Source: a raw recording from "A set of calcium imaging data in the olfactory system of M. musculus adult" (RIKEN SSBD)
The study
In vivo two-photon GCaMP imaging of the adult mouse olfactory system, covering sensory neuron cell bodies, their axon terminals in glomeruli, and mitral/tufted cells. The collection was made to compare activity during nasal airflow (natural breathing, artificial sniffing or continuous flow) and during odors at several dilutions.

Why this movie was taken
It is one of a series of short scans of the dorsal olfactory bulb in an anesthetized mouse, recording ongoing activity in mitral/tufted cell dendrites in glomeruli with GCaMP3 (brighter when calcium rises). No odor is listed; sniff times are unknown. Both panels show the same 509 x 509 µm field (1.99 µm per pixel). Left: fluorescence in gray, fixed contrast, lightly smoothed. Right: dF/F, 5 µm blur; black no change, red +12%, yellow +32%, white +60% or more, blue -10%, cyan -20%. There are only 3 frames, 0.429 s apart (0.0 to 0.9 s). The dF/F reference is the mean of the whole movie, not a separate baseline; detector offset is not subtracted. There is no motion or bleaching correction. Sniffs cannot be resolved, and fast flicker or banding may be aliasing.

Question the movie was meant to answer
Without a listed odor, does the dendritic calcium signal change over this short scan, and if so, where in the field?

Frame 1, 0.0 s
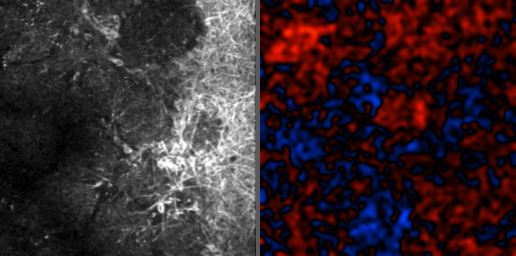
This is the dorsal olfactory bulb, where sensory axons sharing one odorant receptor converge on a glomerulus and excite the apical tufts of its mitral and tufted cells. Calcium enters these dendrites through glutamate receptors and voltage-gated channels, so GCaMP3 reports their drive and spiking. Nasal airflow alone can excite sensory neurons, and the network is also spontaneously active, so the scan asks whether tufts fluctuate without a listed odor.

Fine dendrites fill a rounded glomerulus about 100 µm wide near the field's center. Ring-like cell bodies with dark, indicator-poor nuclei cluster beside it, probably external or superficial tufted cells. The dense fiber mesh along one flank is probably lateral dendrites in the external plexiform layer, reached where the bulb curves through the focal plane.

Calcium already appears uneven between territories. The dim territory beyond the upper soma cluster stands highest, about 7% above its three-frame mean and up to 14% in its core, and the large, dim round territory beside that cluster sits about 4% above. The central glomerulus is about 5% above over most of its area, 7% along its edge facing the mesh, yet at its mean next to the main soma cluster. Neuropil bordering it and a region below the brightest somata sit 2–3% below theirs. This patchiness suits glomeruli fluctuating independently, but the reference includes later frames, so "high" may only mean about to fall. Sideways tissue motion is too small to produce the edge strip; a focus shift is harder to exclude, and noise makes much of the fine mottling.

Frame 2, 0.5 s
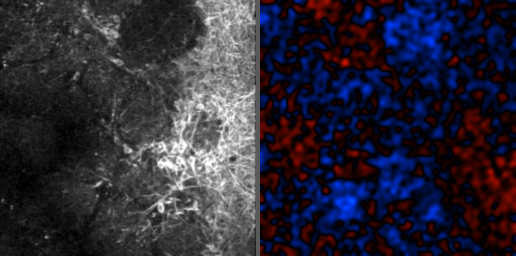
Calcium falls in several glomerular territories over this interval while holding or rising elsewhere, so the pattern of activity is shifting between territories. The largest falls, about 8% of mean fluorescence each, come in the large, dim round territory, probably a sparsely labelled glomerulus, which goes from about 4% above to 4% below its mean, and in the territory beyond the upper soma cluster, which drops from its high level to about its mean. The central glomerulus, including its edge facing the mesh, drops from above its mean to slightly below it. The neuropil beside the lower-left somata falls by nearly 6%, and that flanking the brightest soma cluster by about 4%. The small round glomerulus next to the central one stays slightly low. Meanwhile, part of the lower mesh rises by 1–3%, and the dark region beyond the central glomerulus, on the side away from the mesh, climbs from below to above its mean, though its dimness makes that rise uncertain.

Tufts probably clear calcium as glutamate input wanes, between sniffs or spontaneous bursts; GCaMP3 decays over roughly 200 ms in beating heart cells (PMC4630588), so 0.43 s suffices. The opposite directions argue against uniform bleaching, and the dendrites hold their positions too closely for sideways motion to explain the falls.

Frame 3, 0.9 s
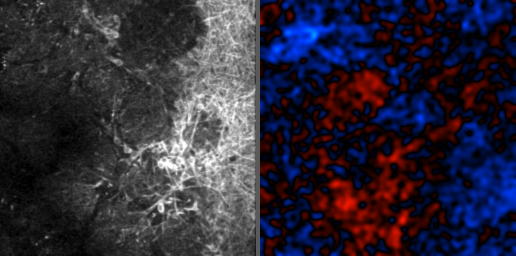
Calcium rises in one compact glomerulus and in the lower neuropil while falling elsewhere, so tufts are again changing separately. The small round glomerulus beside the central one, away from the mesh, goes from slightly below to about 5% above its mean, with spots near 9%, almost filling its outline. Such confinement suits shared glutamate drive to sister tufts, probably from spontaneous or airflow-driven receptor input. Neuropil around the lower-left somata rebounds by about 11% of its mean, and that flanking the brightest soma cluster by about 6%.

The territory beyond the upper soma cluster drops to about 6% below its mean, and 10–15% in its core. The lower mesh, the brightest tissue to change, reverses from about 2–3% above to 4% below, opposite to the lower-left neuropil lying at the same level of the scan. The large dim glomerulus returns near its mean. The central glomerulus stays low, most clearly along its mesh-facing edge, while its part next to the main soma cluster remains near its mean.

Opposite changes argue against bleaching, and sideways motion is too small to cause them. Anesthetized rodents breathe at 2–4 Hz (PMC7378796), so frames 0.43 s apart would catch each glomerulus at a different point of any breathing-locked cycle. Three frames show local fluctuation, not a rhythm or its trigger.

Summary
In the olfactory bulb, sensory axons carrying one odorant receptor converge on a glomerulus and release glutamate onto the tufts of its mitral and tufted cells. Periglomerular and short-axon cells shape that drive. GCaMP3 brightens as calcium enters the tufts, so a glomerulus whose sister cells share input should change as a unit.

At 0.0 s the territory beyond the upper soma cluster (about 7%), the large dim glomerulus and most of the central glomerulus (4–5%) were above their three-frame means, while part of the small neighboring glomerulus and the lowest neuropil were below. By 0.5 s the upper territory had fallen to its mean, the central glomerulus to slightly below it, and the large dim glomerulus and the neuropil around the lower-left somata to 4–6% below; part of the lower fiber mesh, probably lateral dendrites, had risen by 1–3%. By 0.9 s the small glomerulus and lower neuropil were about 4–5% up, whereas the lower mesh was 4% down and the upper territory 6% down, 10–15% in its core. Somata and dendrites kept their arrangement. Waxing and waning receptor input, or spontaneous network activity, probably caused these shifts; in anesthetized rats, blocking the olfactory nerve left most spontaneous firing in the bulb intact (PMC3166066).

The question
Yes for change and place, not for cause. The signal changes in all three frames, and it does so by territory rather than across the whole field, whose average varies by only about 2%. The small round glomerulus is slightly below its mean at 0.0 and 0.5 s and about 5% above it, nearly filling its outline, at 0.9 s. The upper territory makes the largest swing, about 13%, falling at each step. The large dim glomerulus starts high, dips at 0.5 s and returns to its mean. The lower neuropil is highest at 0.9 s, when the lower mesh is lowest.

Opposite directions rule out uniform bleaching as the sole cause. The tissue moves sideways by less than a third of a micrometer, too little to make these changes, and they are several times larger than the noise; focus shifts cannot be excluded. In faster scans from this series, some glomeruli cycle at about 3 Hz while others vary slowly or little, within the breathing range of anesthetized rodents (2–4 Hz, PMC7378796). Frames 0.43 s apart would undersample such a cycle, so the short, self-referenced record leaves true sizes, rhythm and trigger unsettled.

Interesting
First, neighboring glomeruli change out of step: the central one falls from 0.0 to 0.5 s while the small one holds, then stays low as the small one rises. The upper territory and the large dim glomerulus, side by side at the same level of the scan, also diverge. They could have different receptor input or sniff-phase preferences, or inhibit each other. Confidence is fairly high that they differ, low on the cause. Faster imaging with recorded breathing, naris occlusion and local receptor blockers would separate these.

Second, the large dim glomerulus dips across most of its outline despite few visible tufts. Diffuse fluorescence from fine, unresolved dendrites could carry a shared signal, or the glow could be out-of-focus light from other layers. Confidence is low. A static red marker, z-stacks and repeated trials would test it.

Third, the central glomerulus changes unevenly: its mesh-facing edge swings most, about 11% from 0.0 to 0.9 s, while the part next to the main soma cluster hardly changes. Tufts could have subglomerular compartments with separate input, or brighter dendrites crossing the lower part could dilute the signal. A sideways shift of the bright boundary would have to be far larger than any seen. Confidence is moderate for the unevenness, low for its cause. Faster, higher-magnification imaging of single tufts with a calcium-insensitive reference would decide.

